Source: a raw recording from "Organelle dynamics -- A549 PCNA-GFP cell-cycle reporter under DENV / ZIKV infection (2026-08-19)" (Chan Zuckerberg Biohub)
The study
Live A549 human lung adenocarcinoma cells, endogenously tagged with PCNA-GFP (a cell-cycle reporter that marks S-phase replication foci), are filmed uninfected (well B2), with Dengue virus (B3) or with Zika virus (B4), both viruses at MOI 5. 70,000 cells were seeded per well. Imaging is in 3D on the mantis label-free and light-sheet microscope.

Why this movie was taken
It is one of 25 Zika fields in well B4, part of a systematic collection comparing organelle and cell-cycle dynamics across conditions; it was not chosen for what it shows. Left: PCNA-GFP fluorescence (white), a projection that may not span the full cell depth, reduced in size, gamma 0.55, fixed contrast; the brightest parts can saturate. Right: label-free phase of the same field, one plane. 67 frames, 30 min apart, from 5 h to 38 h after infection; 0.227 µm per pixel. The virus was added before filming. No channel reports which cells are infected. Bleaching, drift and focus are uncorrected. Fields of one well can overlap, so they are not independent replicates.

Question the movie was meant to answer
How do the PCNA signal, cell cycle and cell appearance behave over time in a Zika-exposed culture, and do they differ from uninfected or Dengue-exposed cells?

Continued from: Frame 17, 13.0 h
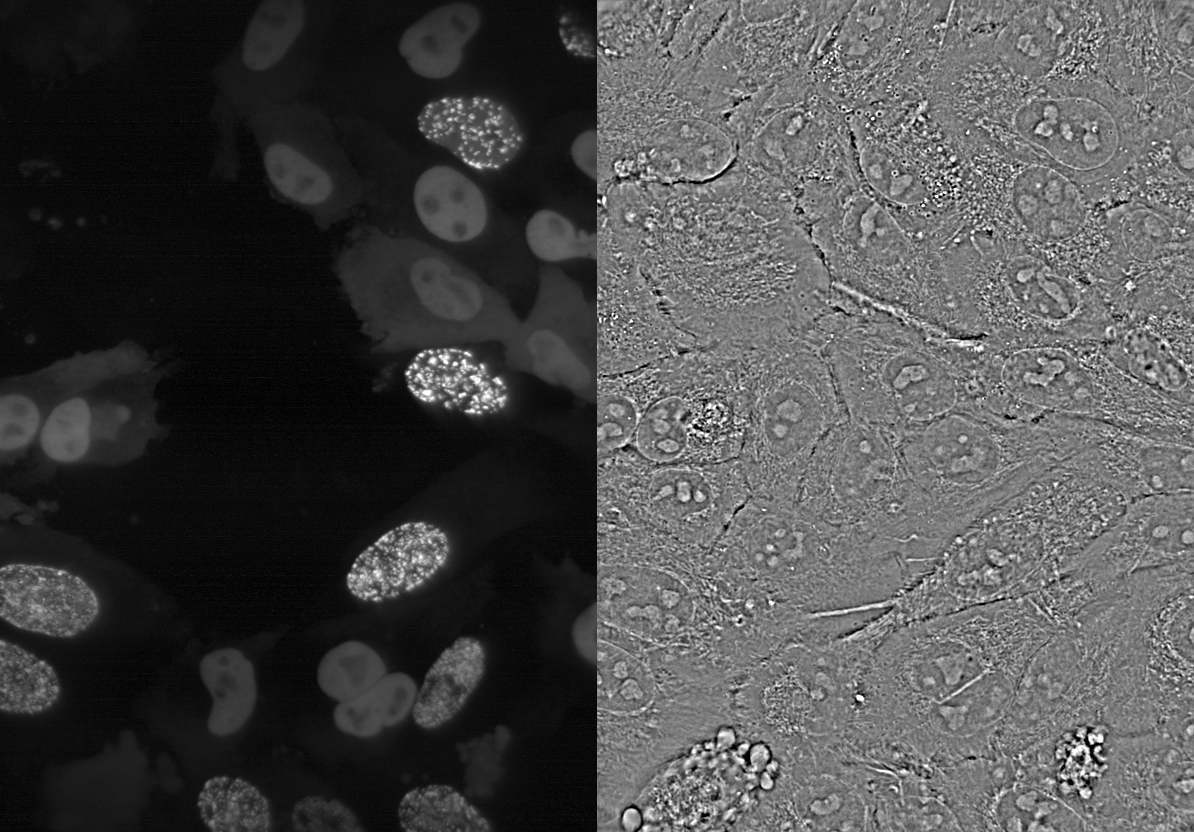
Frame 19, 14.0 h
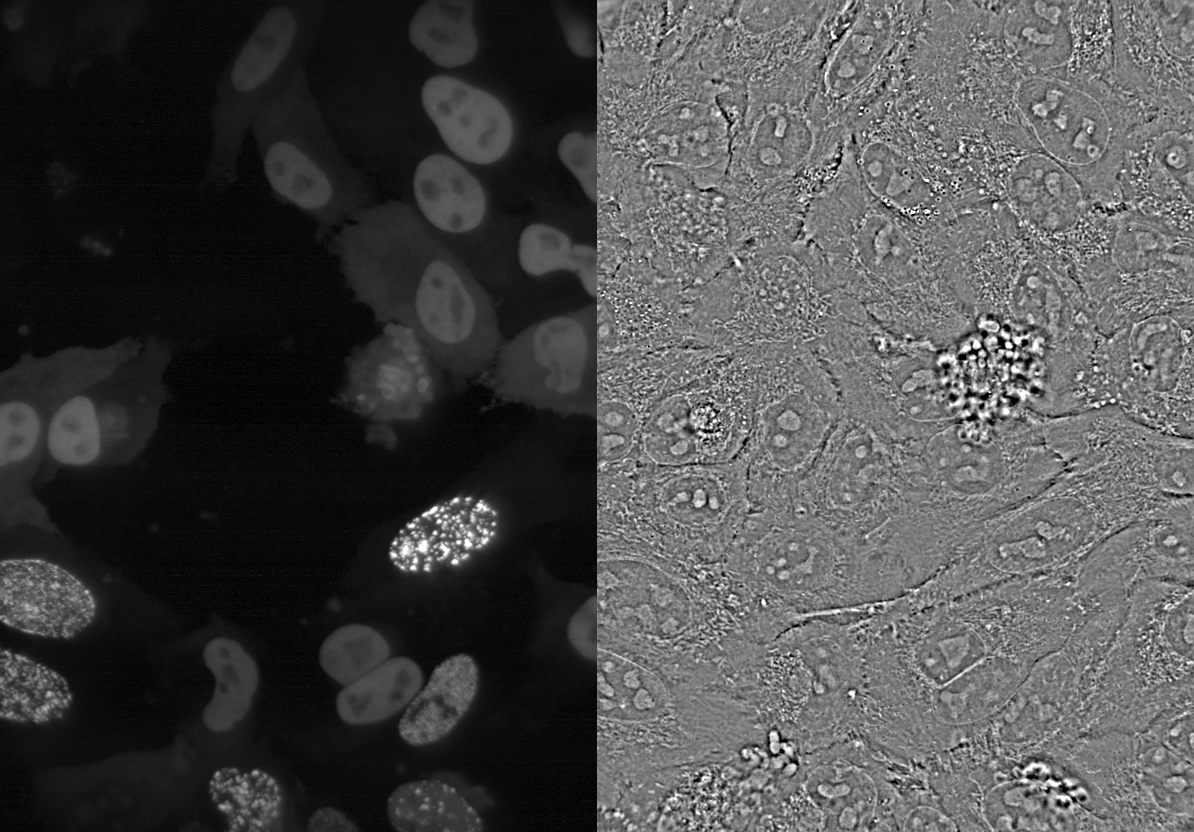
The central replicating cell is very probably dying in late S phase, the clearest death so far in this Zika-exposed culture. At 13 h it carried coarse replication foci in a flat nucleus. By 13.5 h the nucleus had rounded, diffuse PCNA filled the space between fewer foci, mostly at its rim, and the cell surface was blebbing. By 14 h the cell is a contracted mass of vesicles holding dim, fragmented PCNA. Mitosis would not usually begin with foci still loaded, so apoptosis-like collapse fits better. Zika, replication stress or light damage could each be the cause.

Its neighbours keep cycling. The upper-right nucleus lost its late foci by 13.5 h and stays smooth, so it has probably entered G2. The lower-middle nucleus now shows coarser, brighter foci typical of late S, while the elongated one remains finely focal. A reporter-poor cell at the upper left had retracted around condensed chromosomes at 13.5 h and has flattened by 14 h, so it probably divided. The blebbing cell at the bottom edge has flattened partly, weakening the death reading, but its division remains unresolved.

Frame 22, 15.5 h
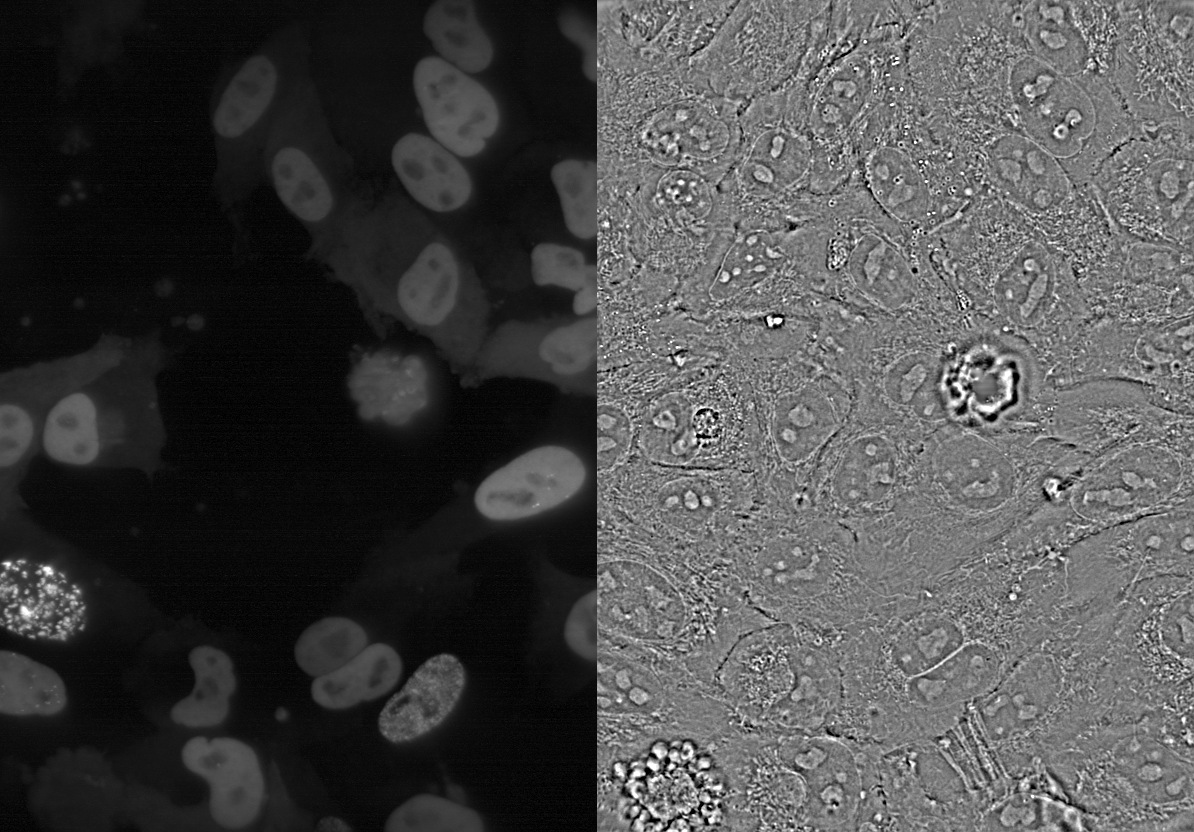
Replication finishes in four cells within 90 minutes, so late S phase is not generally blocked in this Zika-exposed culture. In the lower-middle nucleus, heterochromatic foci shrank sharply by 14.5 h while the nucleoplasm between them brightened, as expected if clamps unload from DNA into the free pool. By 15.5 h only a few spots remain and nucleolar gaps are clear, so the cell is at the S/G2 boundary. Two nuclei near the bottom edge lost their foci over 14.5–15 h, and the lower left-edge one only between 15 and 15.5 h. Its upper neighbour exchanged fine foci for coarse, bright ones, entering late S. The elongated nucleus remains finely focal.

The collapsed central cell shed a PCNA-containing fragment by 14.5 h, then contracted without respreading or dividing, strengthening the death reading. At the bottom left, a PCNA-dim cell has rounded into a mass of blebs with no defined nucleus. If it is the unresolved mitotic cell, its partial flattening was not recovery, and failed division or death is more likely. Infection remains unproven in both.

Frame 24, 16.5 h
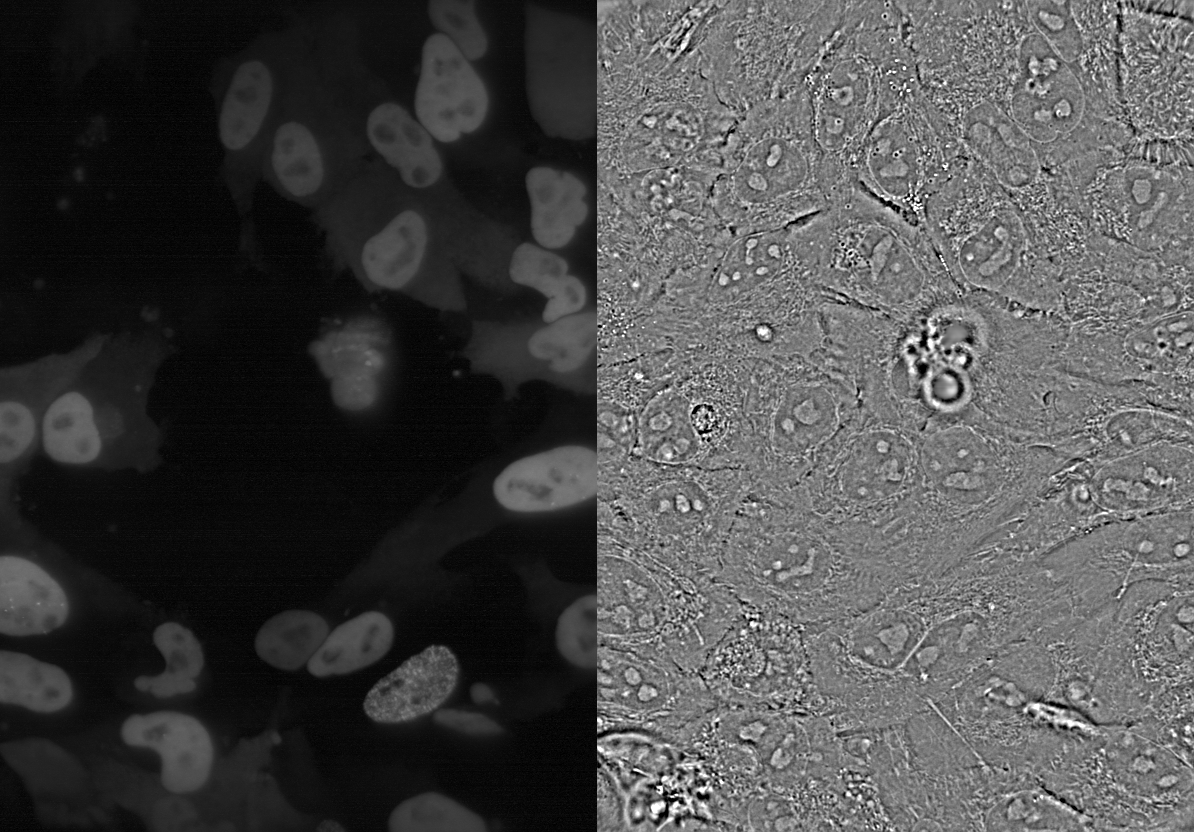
The upper left-edge cell finishes late replication. Its bright heterochromatic foci thin out by 16 h and are almost gone by 16.5 h, placing it at the S/G2 boundary. The lower-middle cell loses nearly all its last spots, so it is probably in G2. Among nuclei fully in the field, only the elongated one remains clearly focal, still finely. At the upper-right corner, a nucleus present at 16 h has given way to dim, even PCNA in a sharp-edged cell with retraction fibres, as in mitotic entry, though much of it lies outside the field.

The dead central cell's many small blebs merge into a few swollen blisters, probably as cortex and volume control fail; retained PCNA argues against complete rupture. The bottom-left cell also develops larger blisters, favouring death.

Near the bottom left, two neighbouring nuclei now curve around granular cytoplasm: a smaller, dimmer one from the 6 h divisions, and a brighter one that left S phase near 15 h. In other work, Zika gathers ER and cytoskeleton around the nucleus (PMC10766649, PMC7708840), which could press on it. But the dimmer nucleus has been bean-shaped beside granular material since about 8 h, soon after birth, which weakens a viral explanation for it.

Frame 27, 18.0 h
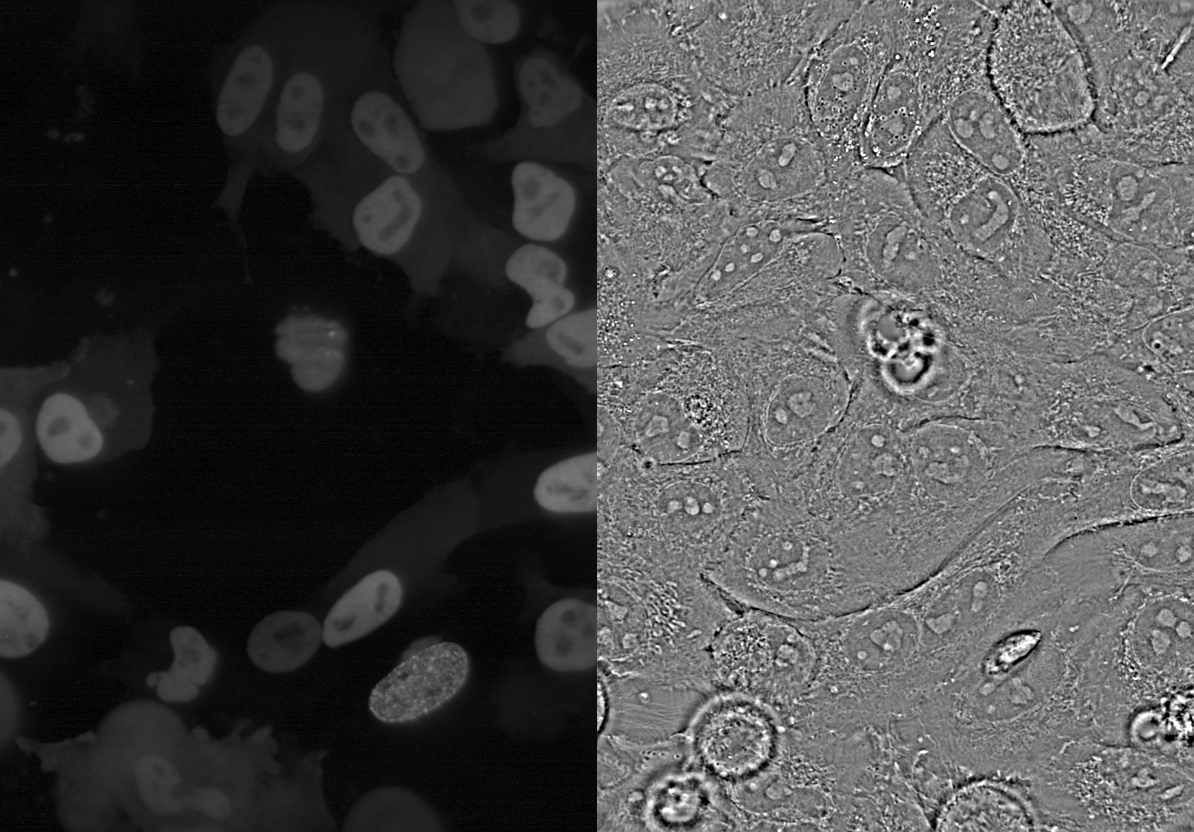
Several cells reach mitosis close together, as expected from the cluster that finished S phase around 13.5–15.5 h, so G2 exit is not generally blocked. The large upper-right nucleus is paler at 17.5 h. By 18 h its PCNA is diluted through a sharp-edged, retracting cell; if this is the nucleus smooth since 13.5 h, its G2 lasted about 4.5 h. A bottom-edge cell does the same between 17.5 and 18 h, and the lower left-edge cell probably does too. The upper-right corner cell ruffled at 17 h, and at least one spreading daughter has a PCNA-refilled nucleus, confirming division.

The brighter hooked nucleus also enters mitosis: its PCNA spreads through a retracting cell by 17.5 h and fills a large round one at 18 h, about 3 h after it left S phase. The dimmer hooked nucleus just above it is unchanged. A flat, ruffled cell with its own dim, bilobed nucleus lies below. Beside the mitotic cell, a smaller rounded body is probably the blistered bottom-left cell, now detaching.

The elongated nucleus stays focal, with a faint rim emerging. A reporter-poor, blistered cell at the lower right may be dying; infection remains unproven.

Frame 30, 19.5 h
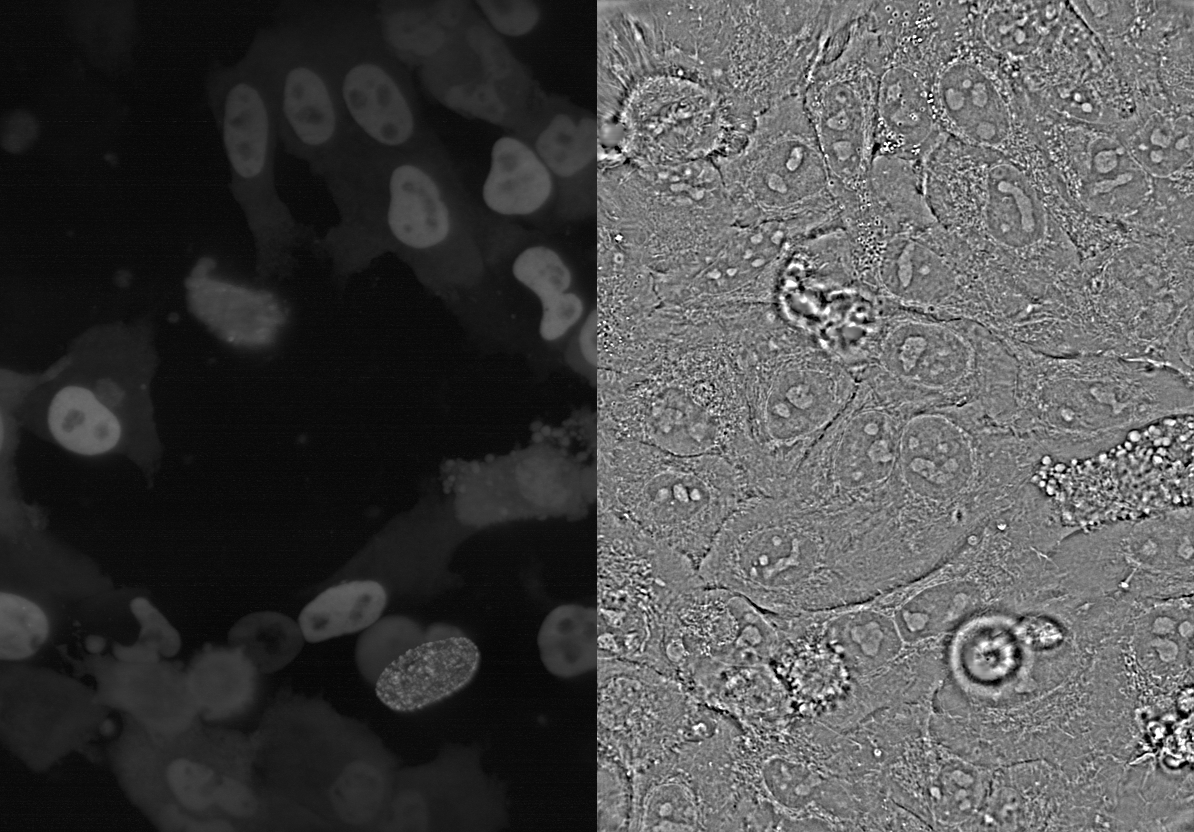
Zika-exposed cells keep passing through mitosis and re-forming nuclei. The large upper-right cell in mitosis at 18 h had two blebbing daughters by 18.5 h, and these are flat again by 19.5 h with dim nuclei starting to regain PCNA. The bottom-edge cell also divided and respread. At the right edge, a smooth, bright nucleus released its PCNA through a contracting cell by 18.5 h. By 19.5 h that cell is respreading under dense blebs with a faint nucleus, so it probably divided, although the field edge hides part of it. A reporter-poor cell at the upper left has newly rounded, with a plate-like structure suggesting metaphase.

Near the bottom left, the brighter hooked cell finished mitosis: by 18.5 h it had two adjoining lobes, and at 19.5 h both daughters are raised and ruffled, with PCNA still spread through them. The dimmer hooked nucleus above keeps a sharp border beside granular cytoplasm. The separate rounded, PCNA-dim cell has floated past them to lie beside the elongated nucleus. It is probably the blistered cell whose mitosis at 12 h went wrong, now detached.

The elongated nucleus remains finely focal about 7 h after S entry. The dead central cell becomes ragged and shifts, never respreading.

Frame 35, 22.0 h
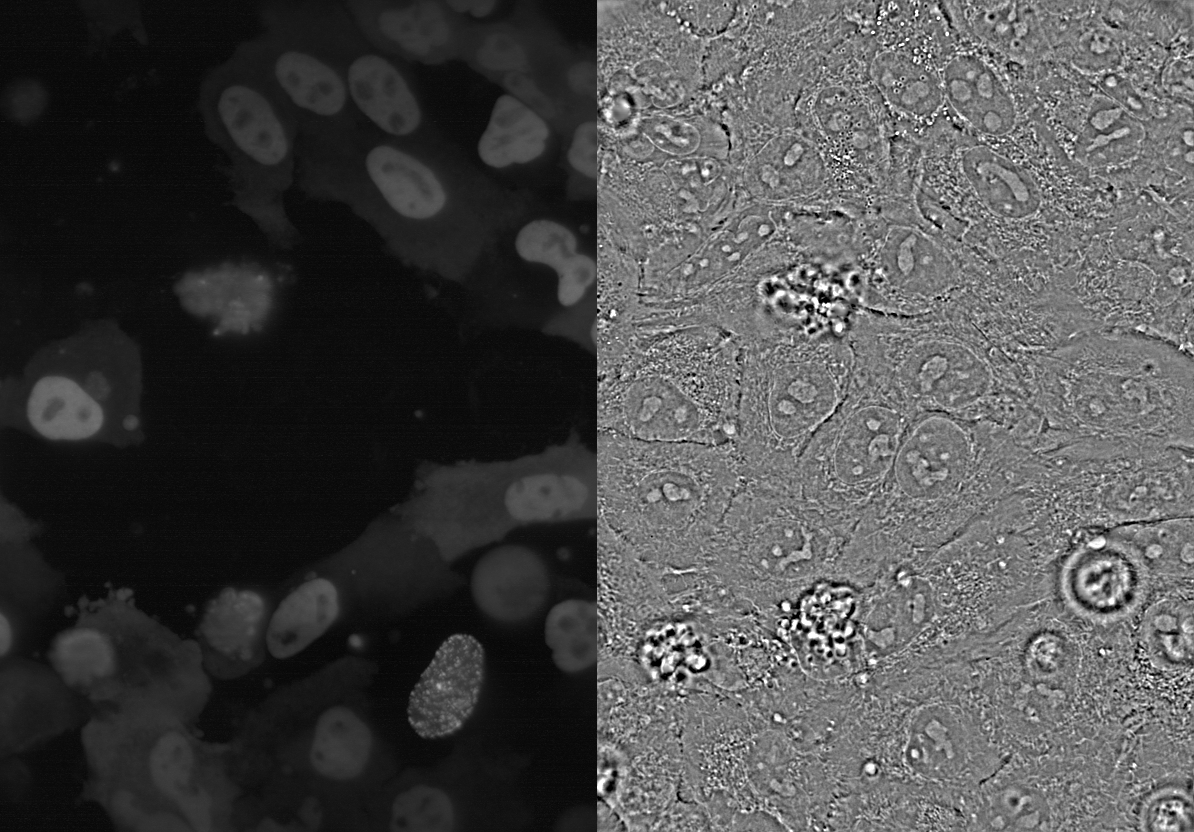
Survival diverges between neighbours: near the bottom left, two cells collapse while others complete mitotic exit. The granular cell with the dimmer hooked nucleus goes first, its nucleus broken into bright fragments at 20 h and the cell compact by 20.5 h. Beside it lie the two daughters born near 18.5 h. At 21 h phase shows nuclear outlines in both, but PCNA is no brighter inside than out, whereas other daughters here refilled their nuclei within 1–2 h. One then blebs violently at 21.5 h and has shrunk to a blistered mass by 22 h, resembling the central dead cell. Poor nuclear re-import may mark a defective mitotic exit before death. A local Zika cytopathic effect is possible, but infection is unmarked.

The drifting rounded cell stays spherical for 2.5 h without dividing or respreading, supporting detachment or death.

The right-edge cell loses its blebs by 20–20.5 h, and its nucleus refills with PCNA around clear nucleoli, strengthening the division reading. A dim nucleus from the bottom-edge division also refills. Beside the lobed cell's remaining daughter nucleus, a small round PCNA-positive body has persisted since about 19 h, reviving the micronucleus reading.

The elongated nucleus is still replicating about 10 h after S entry, and from 20.5 h some foci are larger and brighter, so S phase is advancing.

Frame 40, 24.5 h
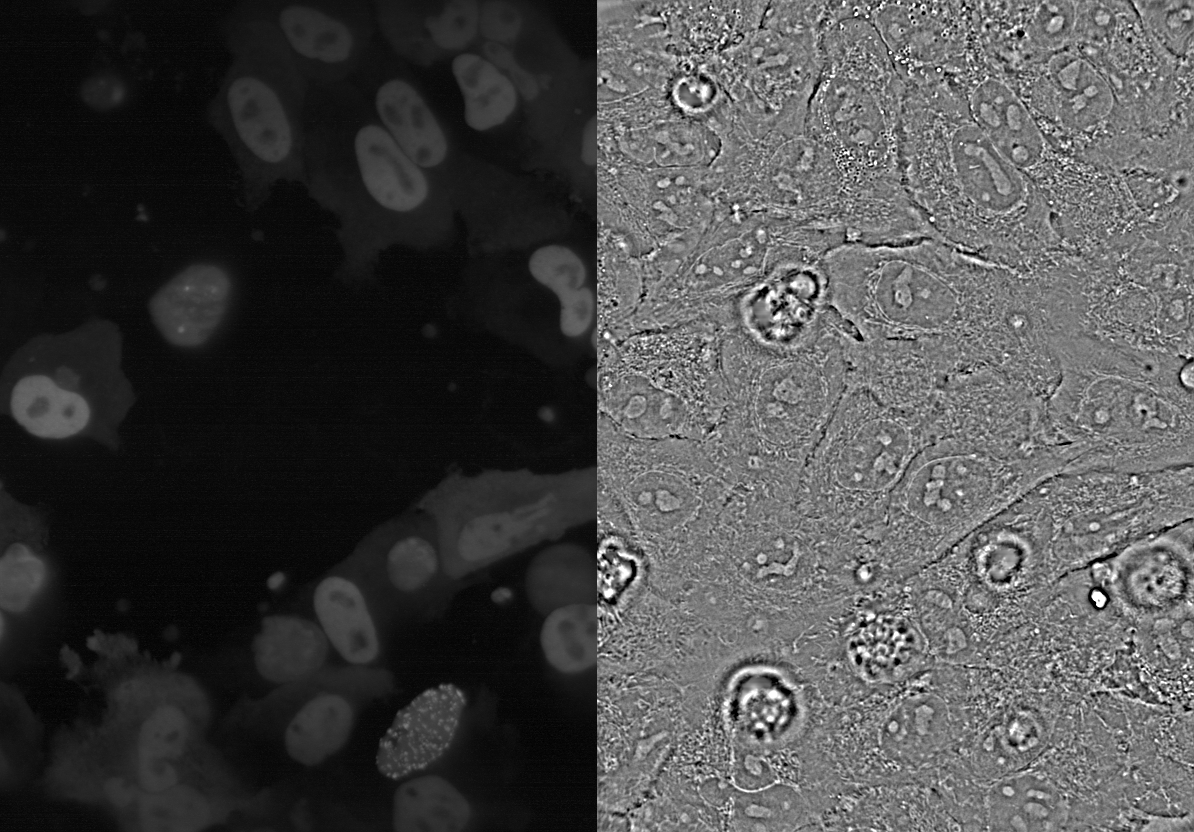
Death is spreading near the bottom left, and the dead cells are losing their anchorage. The two bodies that collapsed by 22 h have rounded and drifted apart, one to the left edge and one across the smooth nucleus beside it, which stays intact. Between 23 and 23.5 h a flat, PCNA-dim cell there collapses into a blebbing mass, then contracts without dividing, so apoptosis-like death is likely again. It is probably the second daughter of the 18 h mitosis; if so, both daughters died within about 5 h of birth, pointing to a fault inherited through that division. The ruffled cell below keeps its own dim, curved nucleus and survives. A local Zika cytopathic effect remains possible but unproven. The central dead cell's blisters merge into a smoother body that retains PCNA.

Survivors still cycle. A central reporter-poor cell shows a metaphase plate at 24 h; the plate is gone by 24.5 h and the area is flat, suggesting division, though daughters are unresolved. The elongated nucleus's foci become larger and better separated, so it is moving into late S about 12 h after entry.

